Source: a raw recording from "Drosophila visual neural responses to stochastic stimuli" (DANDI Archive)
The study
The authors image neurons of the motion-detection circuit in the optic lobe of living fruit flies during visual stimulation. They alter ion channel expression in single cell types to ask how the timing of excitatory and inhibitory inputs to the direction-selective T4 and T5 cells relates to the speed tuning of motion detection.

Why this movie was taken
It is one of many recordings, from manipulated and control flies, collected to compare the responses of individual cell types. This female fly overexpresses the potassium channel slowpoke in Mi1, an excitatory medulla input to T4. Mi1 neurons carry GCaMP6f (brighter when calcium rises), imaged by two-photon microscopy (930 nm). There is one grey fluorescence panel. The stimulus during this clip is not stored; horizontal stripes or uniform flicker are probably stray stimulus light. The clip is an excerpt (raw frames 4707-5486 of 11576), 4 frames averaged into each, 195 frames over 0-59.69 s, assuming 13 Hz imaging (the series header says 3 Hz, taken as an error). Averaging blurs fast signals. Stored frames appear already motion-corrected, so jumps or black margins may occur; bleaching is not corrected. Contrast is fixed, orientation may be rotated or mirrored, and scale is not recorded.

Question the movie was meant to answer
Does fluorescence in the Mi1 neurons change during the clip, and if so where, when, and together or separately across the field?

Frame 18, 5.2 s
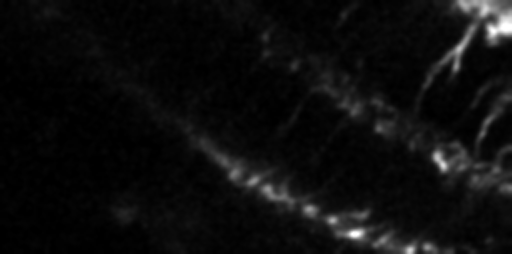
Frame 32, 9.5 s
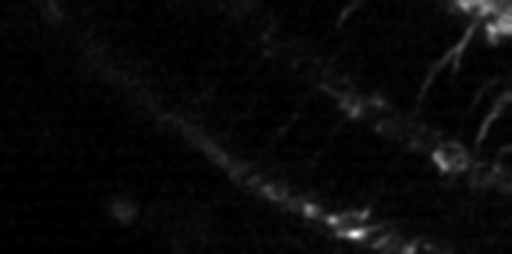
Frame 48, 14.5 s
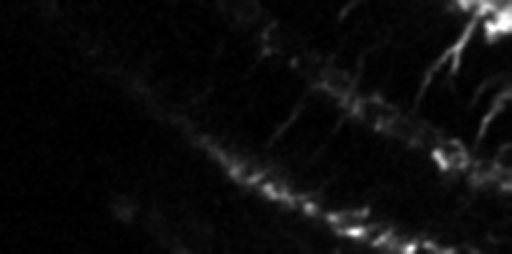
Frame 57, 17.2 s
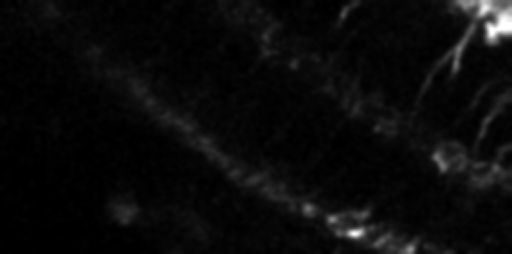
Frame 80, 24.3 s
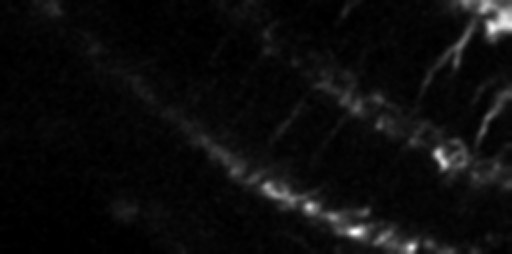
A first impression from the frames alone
The fine flicker may repeat after about 98 frames (about 30 s), not only the slow ten-second cycle. The notes list several brief events with a similar partner about 98 frames later. The one-frame drop and rebound at 25.5-25.8 s match those at 55.7-56.0 s. The brief dip at 14.8 s matches 44.9 s, and the fade-then-surge at 18.8-19.4 s matches 48.6-49.5 s. The crescent is bright at 3.1-3.7 s and again at 33.2-33.8 s. The varicosity pair and faint M9-10 brighten at 6.2 s and 36.3 s. Frames at 20.3 and 50.5 s also look alike. Inference: the stimulus may be a fixed sequence lasting about three slow cycles. Some one-frame exchanges that the notes suspected were focal shifts would then be stimulus-locked, either as calcium or as stimulus-evoked brain movement. Against it: these pairs were chosen after the fact. The drop at 57.2 s meets a bright frame near 27.1 s, the mid-array peak at 43.7 s meets a low near 13.5 s, and the varicosity peak at 12.0 s has no noted partner near 42 s. Only two repeats fit in the clip.

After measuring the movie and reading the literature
A 30-second repeat in the flicker is weak
The fast flicker of these fly visual neurons resembles itself only weakly after 30 seconds, far less than a true replay should, although one of the clip's six ten-second cycles closely matches the flicker in three other flies and so was probably set by the hidden visual stimulus.

Mi1 neurons relay brightness increases to the fly's motion detectors. Here their fluorescence rises and falls every ten seconds with a faster flicker on top. The first reader suspected that this flicker replays after about 98 frames (30 s) because the hidden stimulus is a fixed sequence. Two decisive tests, the full recording and the stimulus log, could not be run.

A 98-frame resemblance exists in the clip but is weak. It is the best lag for both the pattern of active pixels and the average traces (tissue r 0.32, background 0.35), and shuffles rarely reach it. Much counts against it. Without the pairs the reader chose, it barely beats lag 26. Removing harmonics of the slow cycle erases it, although that test is biased. Cycle by cycle it passes its null in 0 of 3 background and 1 of 3 tissue comparisons. The strongest background self-match lies at lag 40. Pair 89/187 is opposite. None of four comparable clips has a lag-98 trace peak.

Other flies show what shared stimulation looks like. Two flies match in 6 of 6 cycles (background r 0.78-0.92). A control fly matches one of them in 4 of 6 background and 5 of 6 tissue cycles, with sub-frame timing wander that lowers correlation at any single integer lag. Allowing for such wander did not raise the lag-98 value, and a simulated replay gives r 0.61-0.77. A complete 30-second loop is therefore unlikely.

The idea of a fixed sequence is partly right. In one of the clip's six cycles (frames 131-163) the flicker matches all three of those flies, first of 157 lags each time. The dip at frame 147 and the peak at 151 recur in the two listed, other2 and other5. These events are probably stimulus-locked. A second cycle matches clearly in the control fly; the first three match in none, and a fourth fly, early in its recording, does not match. Whether the remaining flicker is stimulus-locked is thus untested.

Calcium or stray light? Fast modulation grows with pixel brightness, as calcium would, but after removing background the match survives in two flies (0.51, 0.58) and not the third (0.19). In-plane shifts do not repeat; focus shifts were not measured.

A partial recurrence remains possible: frames 53-85 resemble 151-183 (tissue r 0.69), and patterns at lag 97-98 are slightly raised in three of four other clips.

Noise-driven Mi1 responses are already used for receptive-field mapping. The source paper could not be opened. No new biology is claimed.

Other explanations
(1) The whole sequence loops every 30 s (8%). For: lag 98 ranks first. Against: r 0.32 where 0.61-0.77 is expected; 0 of 3 background cycles pass; opposite pair 89/187; 0 of 4 other noise clips. Caution: identical stimulation with sub-frame timing wander can look weak at one integer lag (other2 x other5 gave 0.29-0.63 in several cycles), but a sub-frame search restored most of those and did not raise main lag 98.
(2) Part of the stimulus, or some bars, recurs near 30 s (15%). For: field-mean-removed pattern at 97-98 raised in 3 of 4 other clips; main frames 33-65 resemble cycle 5 of other2 and other5 in tissue (0.57, 0.52, rank 1). Against: other3 only 0.33 (rank 4), background 0.31-0.46 and never first; main cycle 2 fails its background null.
(3) Residue of the ten-second cycle plus selection of pairs (about 65%, overlapping the best explanation). For: smaller peaks near 33, 66 and 130; loss on harmonic removal. Against: 98 exceeds those in main.
(4) Brain movement. In-plane shifts have r 0.04 and 0.04 at lag 98. Focal shift, including stimulus-evoked focal shift, was not tested and is not excluded.
(5) Stray light rather than calcium. Fast modulation grows with pixel brightness (SD 0.42 dimmest to 12.2 brightest), unlike additive light, and tissue partly trails background. Against calcium alone: after removing background the cycle-5 match is 0.51 (other2), 0.58 (other5), but only 0.19 and rank 19 of 157 in other3.

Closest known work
Nearest opened: PMC13211874 (passages): Mi1 GCaMP6f by two-photon imaging during ternary noise, receptive fields by reverse correlation, responses averaged over two stimulus epochs when repeated. Same: noise-driven Mi1 calcium. Differs: no slo overexpression, no 30 s self-similarity, no alignment by stray light. PMC8371135 (passages): ternary noise in Tm9 and T5. PMC10256145 (passages): Mi1 with a 3-minute pre-rendered noise stimulus and repeated steps. PMC9474608 (source): could not be opened. Left as new: nothing biological; only the unproven 30 s partial recurrence in one clip.

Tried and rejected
Complete 30 s loop: against, by cross-fly control and simulation. In-plane movement as cause: no lag-98 peak. Lags 65 and 130 as the true period: no stronger. Duplicated frames: not supported, correlations far below 1 at all lags. Processing: four-frame averaging and a non-integer period could weaken a repeat, but the half-frame simulation leaves 0.82; projection plays no part in a single plane; the excerpt allows only one lag-98 comparison per frame and about three cycles; fixed contrast clips dim background and 225 saturated pixels, neither of which creates a lag; stored motion correction could leave jumps, but measured shifts do not repeat. Not runnable: full raw recording, stimulus log. Inconclusive: harmonic removal, which biases all multiples of the cycle downwards. Positive controls: other6 flashes found within one fly at lag 13, r 0.87, and other2 x other3.

